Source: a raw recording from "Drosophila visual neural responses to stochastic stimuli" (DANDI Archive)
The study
The authors image neurons of the motion-detection circuit in the optic lobe of living fruit flies by two-photon microscopy during visual stimulation. They alter ion channel expression in single cell types to ask how the timing of excitatory and inhibitory inputs relates to the speed tuning of motion detection. Mi1 neurons are excitatory medulla inputs to the direction-selective T4 cells.

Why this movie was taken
It is one of many recordings of Mi1 activity, here from a female control fly with no manipulation listed (Mi1_GC6f); other flies carry RNAi against ion channels in Mi1. One grey panel shows GCaMP6f in Mi1, brighter when calcium rises (excitation 930 nm). The clip lasts 59.69 s (195 frames, about 0.31 s apart, each the average of 4 raw frames) and comes from late in the session (raw frames 10137-10916 of 11576). Timing assumes 13 Hz imaging; the header's 3 Hz is taken to be an error. What was shown during the clip is not stored. Averaging hides fast changes. Contrast is fixed, with 1 px smoothing. Stored frames appear already motion-corrected, so black margins and jumps can occur; bleaching is not corrected. Stripes or uniform flicker are probably stray stimulus light. Scale and orientation are unknown. The clip was not chosen for its content and may be uneventful.

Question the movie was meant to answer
How does calcium in Mi1 neurons of a control fly vary over time during a session with visual stimuli, and where in the field?

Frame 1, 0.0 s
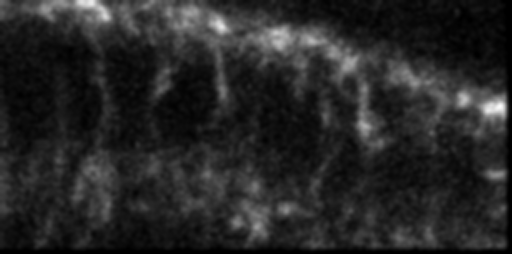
Mi1 neurons are columnar cells of the medulla, roughly one per visual column, so a row of them samples neighbouring points in visual space. From other work, each Mi1 receives lamina input, chiefly from L1, and depolarises to local brightening [PMC5435463, PMC6079023]. Its dendrites arborise in layers M1 and M5 [PMC7655108] and its axon ends in M9/M10, where it excites T4 dendrites. T4 compares this input with differently timed excitation and inhibition to compute motion direction, so the ion channels that shape Mi1's time course matter for speed tuning. This control fly provides the unmanipulated reference.

Here GCaMP6f outlines that layered plan: a curved, nearly continuous band of bright arbors borders dark tissue, and thin neurites leave it to cross a darker zone toward a dimmer, patchier layer. The bands are probably two of Mi1's arbor layers, but with orientation unknown I cannot say which. Neurites are visible only in part, probably because the optical plane cuts them obliquely.

Brightness is uneven: the band over the middle columns and at the far end is strong, while the deep arbors are about half as bright. One frame cannot separate high calcium from dense membrane or strong GCaMP6f expression. Changes within the same column over time will be the evidence for activity.

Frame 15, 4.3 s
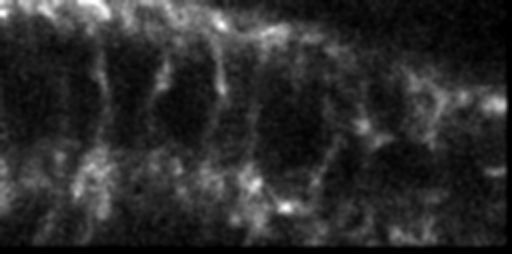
Mi1 calcium probably falls in the middle and far columns while it holds or rises in the columns around the large deep arbor. Between 1.2 and 2.5 s the band over the knotted column, the neurite running down from it and the far band patches lose a third to a half of their signal, and they stay low to 4.3 s. The swelling, or knot, on that neurite loses less and stays fairly bright. From other work, Mi1 calcium falls when a local light step ends, so a stimulus leaving these columns would explain the drop, but what was shown is unknown.

The nearer columns do not follow. The large deep arbor and two mid-row neurites end about 20–40% brighter than at 1.2 s, and one small deep spot is strongest at 4.3 s. If these arbors are M9/M10 terminals, higher calcium would favour transmitter release onto T4. Opposite changes along the row exclude a uniform loss of light.

The plane may also shift slightly: the knotted neurite fades more than its knot, and a thin neurite a few columns away becomes easier to trace. A tilt could add to the contrast between columns.

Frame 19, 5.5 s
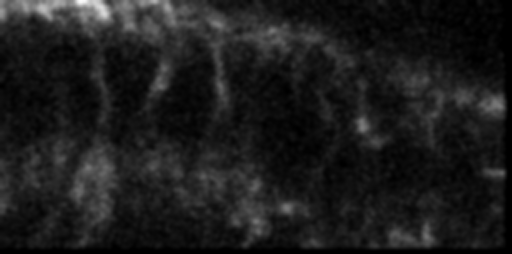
Mi1 signal falls across most of the field, middle band and deep arbors alike, so a shared change in focus or collected light probably adds to any calcium decrease. The middle band, the mid-row stalks and the deep arbors beneath them lose roughly 40–50% between 4.3 and 5.5 s, and the dark gaps between columns dim as much. The small deep spot drops most sharply by 4.6 s and then keeps falling without moving. The arbor beside it falls, partly recovers at 4.9 s and is dimmest at 5.5 s. GCaMP6f decays within a fraction of a second to about a second in other fly neurons, so calcium clearance could be this fast.

The fall is not fully uniform. The band over the large deep arbor's column keeps most of its brightness, and two upper neurites fade less than the arbors below. The fine process linking arbor and spot disappears and the large arbor loses its internal texture, as defocus or a weaker signal would both give. Because unlabelled gaps dim too, this reversal is weak evidence for activity by itself.

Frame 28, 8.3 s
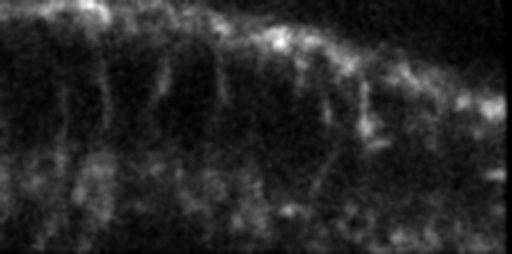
Different groups of Mi1 columns brighten in turn, which fits calcium rising at different visual-field positions. The column with the large deep arbor brightens first in stalk and arbor, briefly at 5.8 s and again near 6.8 s. By 7.4 s both have dropped, along with the band above, while the arbor's outline stays recognisable, as a calcium transient would predict.

As that column falls, the band over the middle and far columns switches on. From 7.1 to 8.3 s the middle and knotted-column band at least doubles, the knotted stalk gains as much, and the far patches nearly double, all in place. Several deep arbors and the oblique neurite beneath them brighten too, by about half or more, whereas the large deep arbor ends at its starting level. A rise in band, stalk and deep arbors of the same columns is what depolarisation spreading along Mi1 would give. A local brightening could drive it, but the stimulus is unknown.

Refocusing may contribute, because short neurite segments below the band sharpen and the knotted stalk blurs at 7.4 s before returning crisp. It is not needed to explain the step, which leaves the pattern of neurites unchanged.

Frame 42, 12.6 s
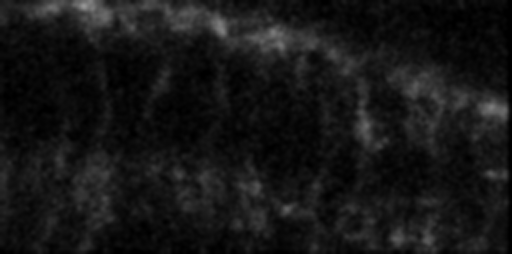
Mi1 calcium probably stays raised in the middle and far columns for about four seconds and then falls within one 0.3 s step, while the columns around the large deep arbor decline earlier. After a shared peak at 8.9 s, the large arbor and its stalk lose nearly half their signal by 10.5–11.1 s. Over the same seconds the band over the middle and far columns keeps most of its brightness. From other work, Mi1 answers a light step with a transient followed by a plateau that ends when the light goes off [PMC13211874], so a lasting stimulus in part of the visual field would give this pattern, but what was shown is unknown.

Brief rebounds at 11.4 and 12.0 s lift all columns together, so they could be shared input or a shared change in focus or collected light. At 12.6 s the middle and far band, the knotted stalk and the far patches lose about a third between two frames. The large arbor and several deep spots lose much less, so uniform dimming cannot explain the step. The large arbor and knot keep recognisable outlines through the rebounds.

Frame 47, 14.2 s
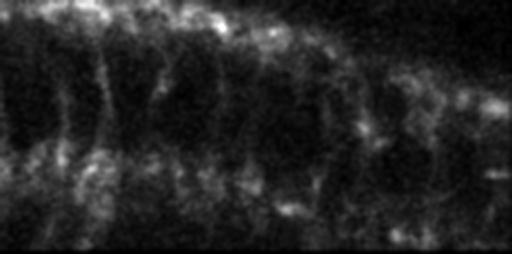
Calcium probably rises in a group of neighbouring Mi1 columns after a low phase. From 12.6 to 13.5 s most arbors stay dim, then those around the large deep arbor brighten at 13.8 s and much more by 14.2 s. In these columns the band doubles and stalks and deep arbors rise two- to threefold, as expected if depolarisation opens calcium channels along the neurite or spreads from the input layer to the output layer. The order of the layers cannot be resolved at this sampling.

The knotted column barely shares the rise: its knot gains about a third and the segment above does not change. The middle and far band gains at most about half. This difference along the row makes a uniform gain a poor explanation, although the dark gaps brighten by about half too, so part of the increase is probably shared light or focus. A local stimulus could recruit only some columns, but the stimulus is unknown.

The column beside the large arbor starts earliest: its stalk, deep arbor and varicosity climb together from 13.2 s. A shared climb in one column fits local calcium at least as well as refocusing. The large arbor also gains a sharp, curved inner process, so some change of plane remains possible.

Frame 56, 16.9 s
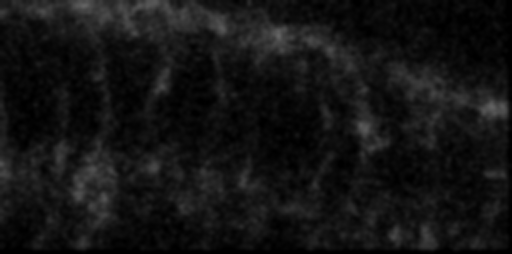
Mi1 calcium probably falls in two steps, first in the columns that had just brightened and then across nearly the whole row. By 14.8 s the stalks and deep arbors around the large arbor have lost much of their 14.2 s gain, while the knotted stalk stays bright. This supports a brief transient in a subset of columns, ended by calcium extrusion and buffering once the drive drops. A weaker rebound follows: the neighbouring column is bright again at 15.1 s and band and several neurites are brighter around 16.0 s, then both layers dim through 16.6 s and are very faint at 16.9 s.

The large arbor and knot keep their outlines in that last fall, as a shared calcium decrease would predict, perhaps from wide-field darkening, although the stimulus is unknown. The unlabelled gaps between columns and the tissue beyond the band dim in step, so weaker light collection or defocus probably adds to it. The small deep spot is nearly lost by 16.9 s. An oblique neurite beside the spot is easier to trace at 14.8–15.1 s without becoming brighter, a hint of a small change of plane.

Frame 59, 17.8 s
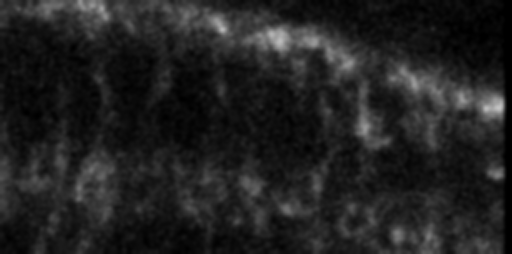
Mi1 calcium probably switches on again in the middle and far columns, ending the 16.9 s low. The band over the knotted stalk and the columns beyond it roughly doubles in place, partly by 17.2 s and most by 17.8 s. The knotted stalk, the oblique neurite near it and deep arbors beneath gain signal as well, so both layers of these columns rise together. The large deep arbor gains only about 30%, so a uniform gain in collected light is a poor explanation. A local brightening could drive this subset of columns, though the stimulus is unknown.

The rise resembles the one at 8 s in place, size and speed, which suggests that the same columns receive the same kind of input again.

Focus and shared light still contribute. The dark gaps between columns brighten along with the band, the far branched arbor clears at 17.2 s, blurs at 17.5 s and returns, and a ring-shaped deep arbor emerges. The changing black margins show that motion correction moved the frame. These effects make the size of the calcium increase uncertain rather than its location.

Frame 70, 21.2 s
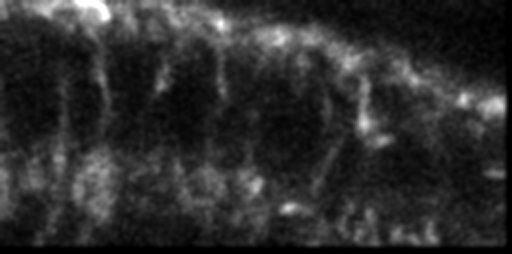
Mi1 calcium probably stays raised in the middle and far columns throughout this interval, with shorter fluctuations shared by most of the row. After a dip at 18.2 s, the middle and far band holds a high level from 18.5 to 21.2 s. GCaMP6f would lose a single brief transient sooner, so these columns are probably driven for several seconds; from other work, Mi1 calcium keeps a plateau during sustained light [PMC13211874].

On top of this, the knot, the large deep arbor and the small deep spot brighten by 18.5 s, dim at 19.1 s, recover at 19.7 s, fade by 20.6 s and are bright again at 21.2 s. The knot and its side branch keep their shape and place throughout. Irregular changes in luminance could drive this shared pattern, but the dark gaps follow it weakly, so shared light or focus may add to it.

The last rise is strongest around the large arbor's column, in band, stalk and arbor, while the band over the middle and far columns changes much less. A uniform gain in collected light therefore explains it poorly. Stalks and an oblique neurite look blurred at 20.6 s and crisp at 21.2 s, so a small focus change may exaggerate this rise.

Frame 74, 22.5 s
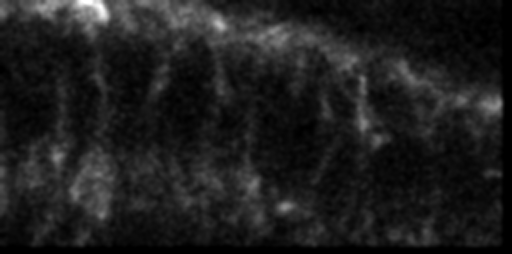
Mi1 calcium probably switches off in the middle and far columns at the end of this interval, closing a period of about four seconds in which they stayed raised. By 21.8 s the deep arbors have dimmed, including the large one and the small spot, while the far band patches stay bright. At 22.2 s several deep arbors rebound, then by 22.5 s the middle and far band, the knot and most deep arbors dim together. The middle and far band loses about 40% in a single 0.3 s step, with little warning.

The same kind of abrupt loss came at 12.6 s, also after about four seconds of raised signal. GCaMP6f can decay quickly enough for much of it if excitatory drive stops, perhaps because of local darkening, but the stimulus is unknown. The large arbor, its stalks and the band above lose only about 20–30%, so the step is not uniform.

Shared change contributes as well: the side margin widens, so the frame shifted, and the dark gaps dim with the arbors. However, the knotted stalk stays crisp and a thin neurite above a deep arbor becomes easier to trace, so loss of focus is unlikely to explain the whole drop.

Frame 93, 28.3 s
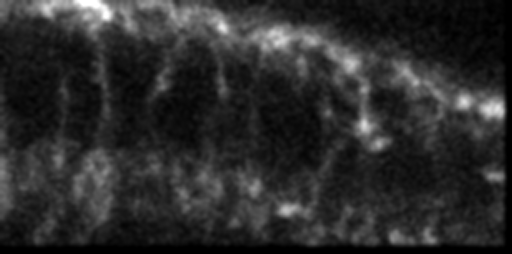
Calcium probably stays low in the middle and far Mi1 columns for about five seconds and then switches on again, while the columns around the large deep arbor follow a different course. The band stays dim after 22.5 s and is faintest around 26.5 s, while the large deep arbor brightens by 25.2–25.5 s and the small deep spot is near its brightest at 26.8 s. Uniform dimming cannot explain that contrast. Calcium could be higher in some deep arbors, perhaps because their columns see a different part of the stimulus, though a small tilt favouring them is possible.

Between 27.1 and 28.3 s the knotted-column band, its stalk and knot and the far patches roughly double in place, and the middle band gains about half. The small deep spot does not rise and the large arbor does not gain, so a general gain in collected light fits poorly. Local brightening could drive these columns, but the stimulus is unknown.

The stalk above the knot returns as a sharp, continuous neurite. Its gain matches that of the band it joins, so it need not have left the plane. This is the third such rise, ten seconds after the last, with raised and low periods of about five seconds each.

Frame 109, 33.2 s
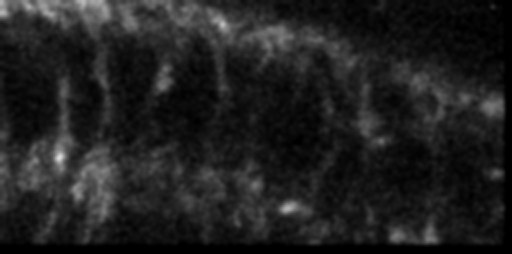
Mi1 calcium probably falls in the middle and far columns while one column next to the large deep arbor gains signal, so activity is uneven along the row. Band, knot and large arbor dim together at 28.9–29.2 s and recover in place by 29.5–29.8 s. The middle and far band then stays high to about 31.4 s, completing another raised period of roughly four seconds, and by 33.2 s its middle and far patches and the knot have lost about half.

The neighbouring column does the opposite. Its stalk, deep arbor and varicosity rise together at 32.0 s and are strongest at 32.9 s, while the large arbor beside it changes little overall. Opposite changes exclude uniform dimming. A stimulus leaving one part of the visual field and entering another would produce them, but the stimulus is unknown.

A tilting plane remains an alternative: that stalk becomes sharp and continuous with its arbor, the knot blurs, and a loop appears in the far band. But stalk and deep arbor gain by the same factor and hold their places, which fits a calcium rise along one Mi1 neurite better.

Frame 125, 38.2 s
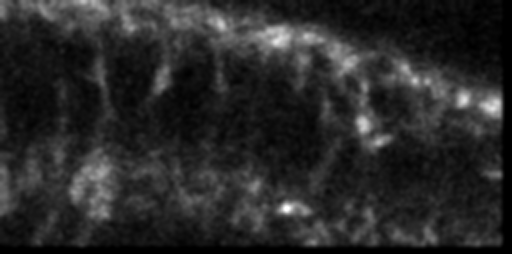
Calcium probably rises again in the middle and far Mi1 columns at the end of this interval, after a low phase, and the column beside the large deep arbor switches off just before. That column does not fade steadily: it dips at 34.2–34.8 s, recovers at 35.1–36.0 s, and then stalk, arbor and varicosity together lose more than half by 37.5 s. Its raised state thus lasts about four seconds and ends as the far columns are about to rise, as if the two groups answer a stimulus in alternation.

The band dims by 34.2 s, stays faint to 35.7 s, and then brightens strongly between 37.2 and 38.2 s. The knotted-column band and stalk more than double and the knot and its side branch rise with them in place, while the large deep arbor changes little, so a uniform gain in collected light fits poorly.

This rise resembles those at 8, 18 and 28 s. A schedule of about ten seconds, with roughly five seconds on and five off, fits a repeating stimulus depolarising these columns. Tissue movement on the same schedule is possible but less likely, because sideways shifts of the tissue do not follow it. The far branched arbor keeps its brightness as neighbouring patches rise, so focus may still shape some detail.

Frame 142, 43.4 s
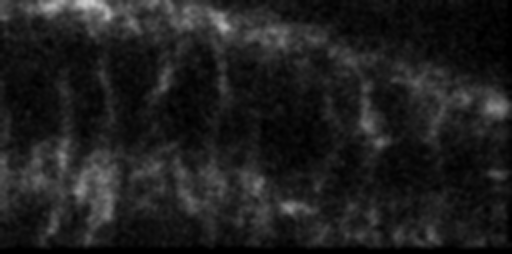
Mi1 calcium probably stays raised across the middle and far columns for about four and a half seconds, then falls abruptly. The band patches, knot and side branch hold their places and their brightness from 38.2 to 42.5 s. GCaMP6f would lose a single brief transient sooner, so the cells probably receive sustained or repeated drive. Other work shows such a plateau in Mi1 during light, with a return to baseline when the light ends [PMC13211874].

The band over the large deep arbor's column brightens by 40.0 s and stays very bright to 42.5 s, while the arbor itself changes less. Calcium could rise locally in that upper arbor, but tilt could also favour it.

Between 42.5 and 42.8 s the middle and far band loses about 40%, and more than half by 43.4 s. The large arbor loses only about a fifth and the neighbouring column about a third, so the fall is not uniform. The dark gaps dim too, so part of it is shared. Similar falls came at 12.6, 22.5 and about 32.5 s, each after four to five raised seconds. This regular on and off pattern is better explained by a stimulus with a fixed schedule than by drifting tissue, though the stimulus itself is not recorded.

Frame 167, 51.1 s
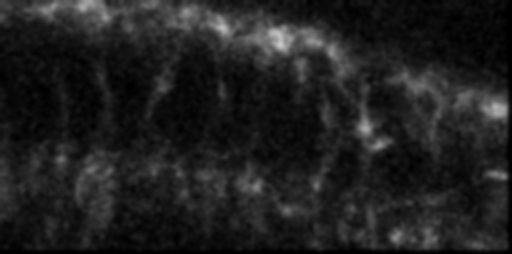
Mi1 calcium probably stays low across most columns until about 48.3 s, then rises in the middle and far columns for the fifth time at roughly ten-second spacing. At 48.6 s every region jumps at once, most strongly the middle and knotted-column band, which double. At 48.9 s much of this is lost again, so that single frame is partly a shared change in focus or light. From 49.2 s the middle and far band is clearly higher than before, by 40–90%, and stays raised to 51.1 s with the knot, as a new period of drive would predict.

The nearer columns rise more briefly. The large arbor and the column beside it are dim at 48.3 s, regain about their 43.4 s level by 49.5 s and lose much of it at 49.8 s. From then to 51.1 s they stay low while the brightest band patch remains high. The two groups of columns are thus not driven together.

At 49.8 s knot and deep arbors blur and dim. The knot recovers by 51.1 s but the large arbor does not, so a focus shift alone explains this poorly. The far branched arbor is clear while the band is bright, so a simple back-and-forth tilt cannot explain everything. Local brightening, repeating on a schedule, could, although the stimulus is unknown.

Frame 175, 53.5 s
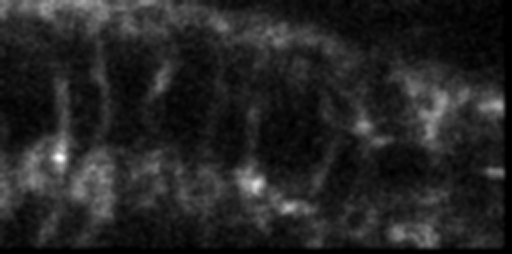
Mi1 columns switch signal here from the middle and far band to the columns around the large deep arbor, most strongly the column beside it. At 51.7–52.0 s the deep arbors are very dim while the middle band keeps much of its brightness. At 52.3 s that column recovers steeply, and at 52.9 s the middle and far band drops by about a third in one step. Then the column's stalk and arbor brighten together, with a sharp gain in one deep varicosity: both have doubled by 53.5 s. Local depolarisation could raise calcium along this neurite, and in M9/M10 this would favour release onto T4, but the layer is unproven.

Other structures join in. A stalk above a bright mid-row deep arbor, the arbor itself and the far branched arbor gain 30–40%, and a rounded outline emerges around the varicosity. These could be columns with the same timing, or a slight tilt bringing them into the plane.

The band fell in the same way at 22.5, near 32.5 and at 42.8 s, and the same column also brightened from 32.0 s. A stimulus alternating between parts of the visual field would explain both, though its content is unknown.

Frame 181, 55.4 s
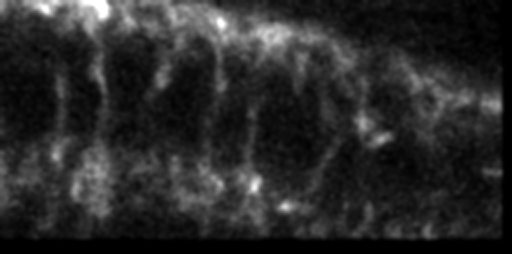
Mi1 calcium probably rises across most columns at the end of this interval, strongest in the band over the large deep arbor's column and in a mid-row stalk. Deep arbors and stalks first brighten to 53.8 s, then both layers dim to a low at 54.5 s. The band recovers first from 54.8 s and intensifies in place to 55.4 s, while the deep arbors mostly lag until the last frame. Depolarisation by lamina input could raise calcium in the upper arbors before the deep ones, but a tilting plane could give the same order.

Movement is involved: a kinked mid-row stalk becomes continuous with the band, a short neurite appears nearby, and the bottom margin widens. The neighbouring column's varicosity and the far branched arbor stay well below their 53.8 s brightness, so a uniform gain in collected light fits poorly.

This rise differs from those at 8, 18, 28, 38 and 48.6 s. The band over the large arbor triples, but the far patches gain only about two thirds and remain well below their raised level. It therefore looks like activity of the nearer columns during the far columns' low phase, not an early turn of the ten-second cycle.

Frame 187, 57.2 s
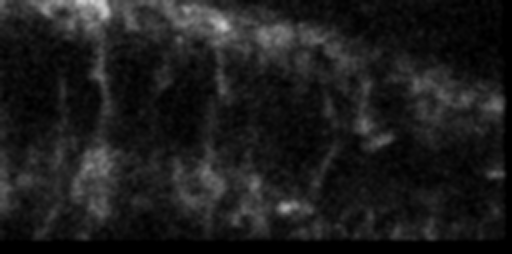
Mi1 calcium probably falls across most columns, ending the rise of 55.4 s. Band and large deep arbor stay bright or gain slightly to 55.7–56.0 s, then both layers drop by 56.6 s. The band partly rebounds at 56.9 s before dimming again by 57.2 s. The large arbor, knot and side branch keep their outlines, as expected if excitatory drive falls and calcium is cleared. This rise lasted about two seconds, closer to a GCaMP6f transient than the four-second plateau after 38.2 s. Wide-field darkening could end it, but the stimulus is unknown.

The small deep spot dips at 56.6 s yet is fairly bright again at 57.2 s, and the oblique neurite above it stays traceable, so uniform dimming is a poor explanation. The plane also moves: the kinked stalk's lower segment is clearest near 56.0–56.3 s and then fades, while the next column's stalk appears higher up as its lower part weakens, then almost vanishes. Defocus therefore probably exaggerates the fall.

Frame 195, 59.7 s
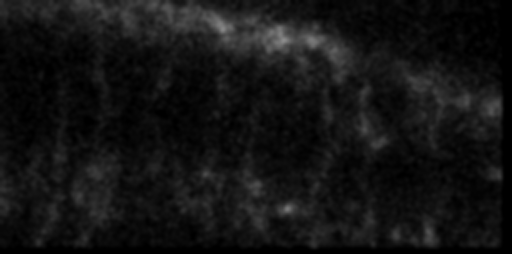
Mi1 signal rises briefly across nearly all columns, then falls over about two seconds to one of the lowest levels in the clip. At 57.5 s band, stalks, knot and deep arbors brighten by 20–80% together in place. Wide-field brightening could synchronise them, but a single-step gain that also lifts the dark gaps fits a shared change in focus or collected light at least as well.

The decline is staggered: the band over the large arbor's column weakens by 58.2 s, while a mid-row band patch stays bright to 58.5 s and the small deep spot outlasts the ring-shaped arbor. Calcium clearance could differ between columns. By 59.4 s nearly everything is lost, dark gaps included, so less light is probably collected as well.

At 59.7 s the mid-row band and small spot partly recover, but the large arbor's column stays faint. The balance has thus moved toward the middle band again, about ten seconds after its last raised period began to settle, which fits a further turn of the same schedule seen under poor signal. The knot has become an elongated process, and a thin neurite appears beneath the far band, so plane movement contributes to this final low. The clip ends without separating Mi1 calcium from movement in these last two seconds.

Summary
Mi1 neurons carry brightening signals from the lamina to T4, with depolarisation raising calcium in their arbors. Here GCaMP6f outlines a row of columns: a bright arbor band, thin stalks and a patchier deep layer, which are probably two of Mi1's arbor layers. Three kinds of change overlap. The middle and far columns switch on near 8, 18, 28, 38 and 48.6 s and off near 2, 12.6, 22.5, 32.5, 42.8 and 52.9 s, with raised and low periods of four to five seconds each. The columns around the large deep arbor follow a different course, with their own rises at 14.2, 32–36, 53–54 and 55–56 s, mostly while the far columns are low. Finally, most of the field fluctuates together from frame to frame, including the dark gaps, with lows at 16.9 and 59.4 s; this shared part probably mixes activity with focus and collected light. The same neurites are visible in averages of raised and low periods, so the regular switching is probably mainly Mi1 calcium, with smaller plane shifts on top.

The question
This movie answers it partly. Mi1 signal varies most regularly in the band over the middle and far columns, on a cycle of about ten seconds that makes up about half of that band's variation; steps can take a single 0.3 s frame. From other work, Mi1 calcium rises at light onset, holds a plateau and returns to baseline at light offset [PMC13211874], which is the shape seen here. Other flies of this dataset, including controls, show a cycle of the same length, clear in three and weaker in one, and in one control nearly all arbors brighten in place. Sideways tissue shifts barely follow the cycle. A shared stimulus schedule is therefore the likeliest cause, but without stimulus times no change can be tied to a particular image, movement in depth cannot be excluded, and layer order remains unresolved. About 60% of all variation is common to the whole field, so uniform dips and rises should not be read as calcium alone.

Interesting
1. The column beside the large arbor tends to gain share when the far columns lose it, clearly at 32–33 and 53 s. Columns may view regions that brighten in alternation, or nearer columns may be released from surround inhibition. I favour the first, with moderate confidence. Test with stimulus logs and receptive-field mapping of each column.

2. Band and deep arbors sometimes diverge, as at 26.5 and 40–42.5 s. Mi1 might regulate calcium separately in each compartment, which would matter for release onto T4. I am unsure, because tilt, or arbors from different columns lying under one another, predicts the same. Test with fast volumetric imaging of single, sparsely labelled Mi1 cells and a calcium-insensitive marker.

3. The knotted column carries a swelling and side branch partway along its stalk, persisting through most of the clip, and the swelling loses less signal than the stalk above when the column dims at 2–4 s. It could be a synaptic site, or an arbor cut obliquely; I have low confidence in either. Test with a z-stack and presynaptic marker, compared with the connectome.

